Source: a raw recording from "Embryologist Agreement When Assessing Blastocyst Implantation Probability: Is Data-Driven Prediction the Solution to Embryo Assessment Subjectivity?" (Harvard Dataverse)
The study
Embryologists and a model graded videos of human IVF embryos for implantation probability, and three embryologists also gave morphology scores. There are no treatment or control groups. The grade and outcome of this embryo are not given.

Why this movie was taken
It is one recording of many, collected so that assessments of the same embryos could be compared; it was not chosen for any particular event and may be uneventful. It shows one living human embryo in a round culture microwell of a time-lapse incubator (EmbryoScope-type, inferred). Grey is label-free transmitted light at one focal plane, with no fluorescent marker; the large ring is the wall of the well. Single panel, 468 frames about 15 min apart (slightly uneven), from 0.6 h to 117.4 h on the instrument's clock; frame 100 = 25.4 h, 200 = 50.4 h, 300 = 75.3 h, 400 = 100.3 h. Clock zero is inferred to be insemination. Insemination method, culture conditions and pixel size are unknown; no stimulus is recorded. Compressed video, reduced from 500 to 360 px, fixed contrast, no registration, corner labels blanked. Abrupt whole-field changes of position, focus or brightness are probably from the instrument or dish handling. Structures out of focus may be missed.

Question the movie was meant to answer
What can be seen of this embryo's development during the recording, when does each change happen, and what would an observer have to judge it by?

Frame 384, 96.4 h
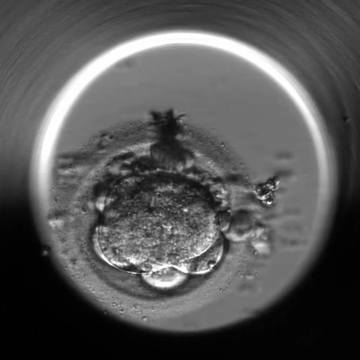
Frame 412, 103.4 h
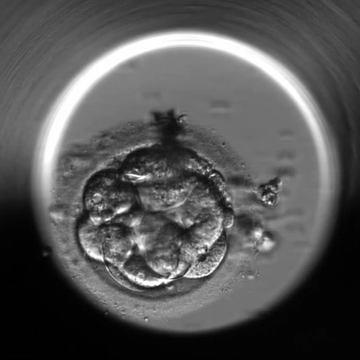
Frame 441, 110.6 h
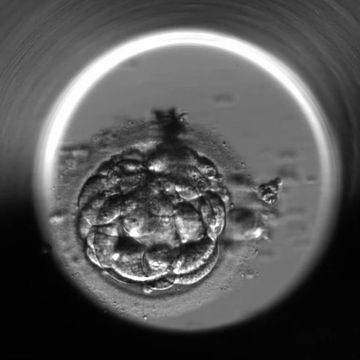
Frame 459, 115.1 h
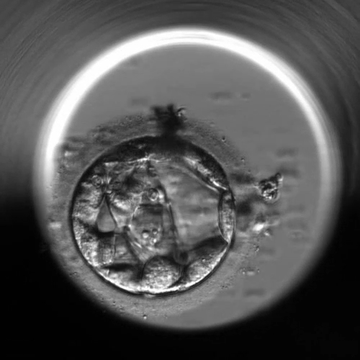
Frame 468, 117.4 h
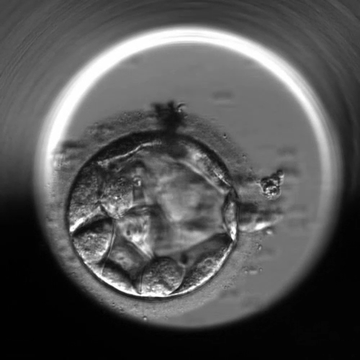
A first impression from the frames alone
A partition bulges into the main cavity, straightens and disappears, as a pressure-driven merger of fluid compartments would. Seen: at 113.9 h a smooth thin border curves convexly into the large cavity. By 115.1 h it is nearly straight and spans from the roof near the cumulus tuft to the floor, and by 117.4 h it has retracted, leaving folds and a strand. The teardrop pocket nearby vanishes by 115.6 h. Known: in mouse embryos small lumens exchange fluid and coarsen into one, and the curvature of a partition depends on pressure difference and tension. Inference: the inner side first held higher pressure, equalized with the blastocoel, and the partition then gave way. This would let label-free curvature report lumen competition in a human embryo. A stretched bridging cell that lost one attachment is the main alternative, because the inner side is not clearly fluid.

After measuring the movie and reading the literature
Retreating inner-cell border, not shown as merging cavities
In one human blastocyst refilling after its cavity collapsed, the inner cells' smooth bulging edge drew back and became nearly straight, but an edge was still there at the end and no bursting was seen, so the movie does not show two fluid chambers merging.

The needed tests, focal stacks with a membrane dye and fluid tracer, cannot be run on this movie; cause and pressure are therefore untested. What follows concerns one event in one embryo.

The open cavity of frames 418-434 is lost by frame 436, about 109 h, and then refills. The reported partition belongs to this re-expansion. The well wall is steady to within a pixel.

A smooth border does bulge into the cavity and later become nearly straight: sagitta about 8-13 px in frames 446-451 and about 2 px in 456-460 (early values approximate). The nearby teardrop pocket is gone at 461.

Two parts of the description fail. The lower border does not vanish: an edge of gradient 8-11 remains in all eight last frames, where the same tracker placed 20-36 px away finds at most 2.2. Only the roof end withdraws. And no rupture step is seen; the border retreats gradually. At 456-459 a curved inner contour and a straighter outer line coexist, so the curved and straight borders may be partly different structures seen in one plane.

The pressure reading needs fluid behind the bulge. The lobe has strong cell-like shading in 4 of 4 frames, +121 to +132, against +22 to +54 for blastocoel. Enclosed pockets in SIXD_1192 have the opposite sign in 6 of 7 placements, and 1.2% of random ellipses are as strong. Results that count against this are real: the lobe value varies from 59 to 144 with placement, one pocket was +50, one VBLI_233 cell overlapped its cavity, and no nucleus was resolved. After frame 450 the inner side overlaps both classes, and by 456-459 its texture is fluid-like, so a thin fluid space there remains possible.

The best reading, inferred at about 65%, is that inner cells and a bridging cell or process are stretched and drawn back as the cavity grows. Of three other movies, KKBT_529 shows a loose parallel by eye, VBLI_233 none, and SIXD_1192 ends too early.

The dataset record does not mention this; the source paper was unavailable. The nearest paper opened, PMC10366360, describes strings joining inner cells and wall in human time-lapse, thought to be elongated by blastulation. Lumen coalescence is shown with fluorescence in mouse (PMC6912163). What is left as new is a single description of a wider border flattening after a collapse, probably ordinary.

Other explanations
1. Pressurized inner fluid compartment equalizing and merging with the blastocoel (the reader's reading), about 12%. For: convex then flatter border, fluid-like smoothness in 456-459. Against: cell-like shading of the lobe in 4 of 4 frames, no rupture step, an edge persisting in 8 of 8 final frames. Curvature alone cannot separate pressure from cell rounding or tension.
2. Different overlapping structures succeeding one another in the focal plane, about 20% as the main cause, and it may coexist with the best reading. For: double contour in 456-459, slow focus or optical-path change as the embryo grows. Against: near-continuous position in 454-460.
3. Teardrop draining into the blastocoel (1 pocket, 1 event). For: fluid-like texture 7.0, lost in about 30 min. Against: cells close over it, no channel seen, and border gradient stays 12.9, 13.7, 11.0 across 459-461. Draining elsewhere, closure or leaving focus are equally allowed.
4. Stage, splicing or decoding artefact, under 3%: steady wall, continuous frames. Single-plane projection of overlapping cells is the real imaging risk and is rival 2.

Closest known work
NEAREST OPENED: PMC10366360: time-lapse of human blastocysts, strings between inner cell mass and mural trophectoderm in 81.2% of 208 embryos; the authors propose they form early and are elongated by blastulation. Same: label-free inner-cell-to-wall connections as the cavity grows. Differs: thin strings, no border curvature. What is left here is one description of a wider border flattening after a collapse.
PMC9366165 (opened in part): strings and pregnancy outcome; discusses filopodia that extend and retract. No curvature or lumen claim.
PMC6912163 (opened in part): mouse, several fluid pockets coalesce into one lumen, imaged by fluorescence; earlier stage.
PMC8445475 (opened in part): coarsening theory citing Dumortier et al. 2019 (not opened); micrometre-sized lumens.
Not opened: Ebner et al. 2020, cited in PMC10366360 as associating strings with spontaneous collapse; PMC10546075 and PMC6993169 (abstracts), collapse and prognosis.

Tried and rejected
Texture as a fluid-versus-cell test: not decisive, since SIXD pockets averaged 14.4, as high as cells. Teardrop area by threshold: leaked, so only visible presence is used. First outline radius stayed near 82 px through the collapse and was replaced. Border traces at 452-453 rejected in both runs. First edge-persistence control was unfair because it was not optimised; rerun with the same tracker, it is clear for 455-468 at 20 and 28 px but uninformative before 455, where other structures score as high. Renewed curvature in 461-465: dropped as evidence.

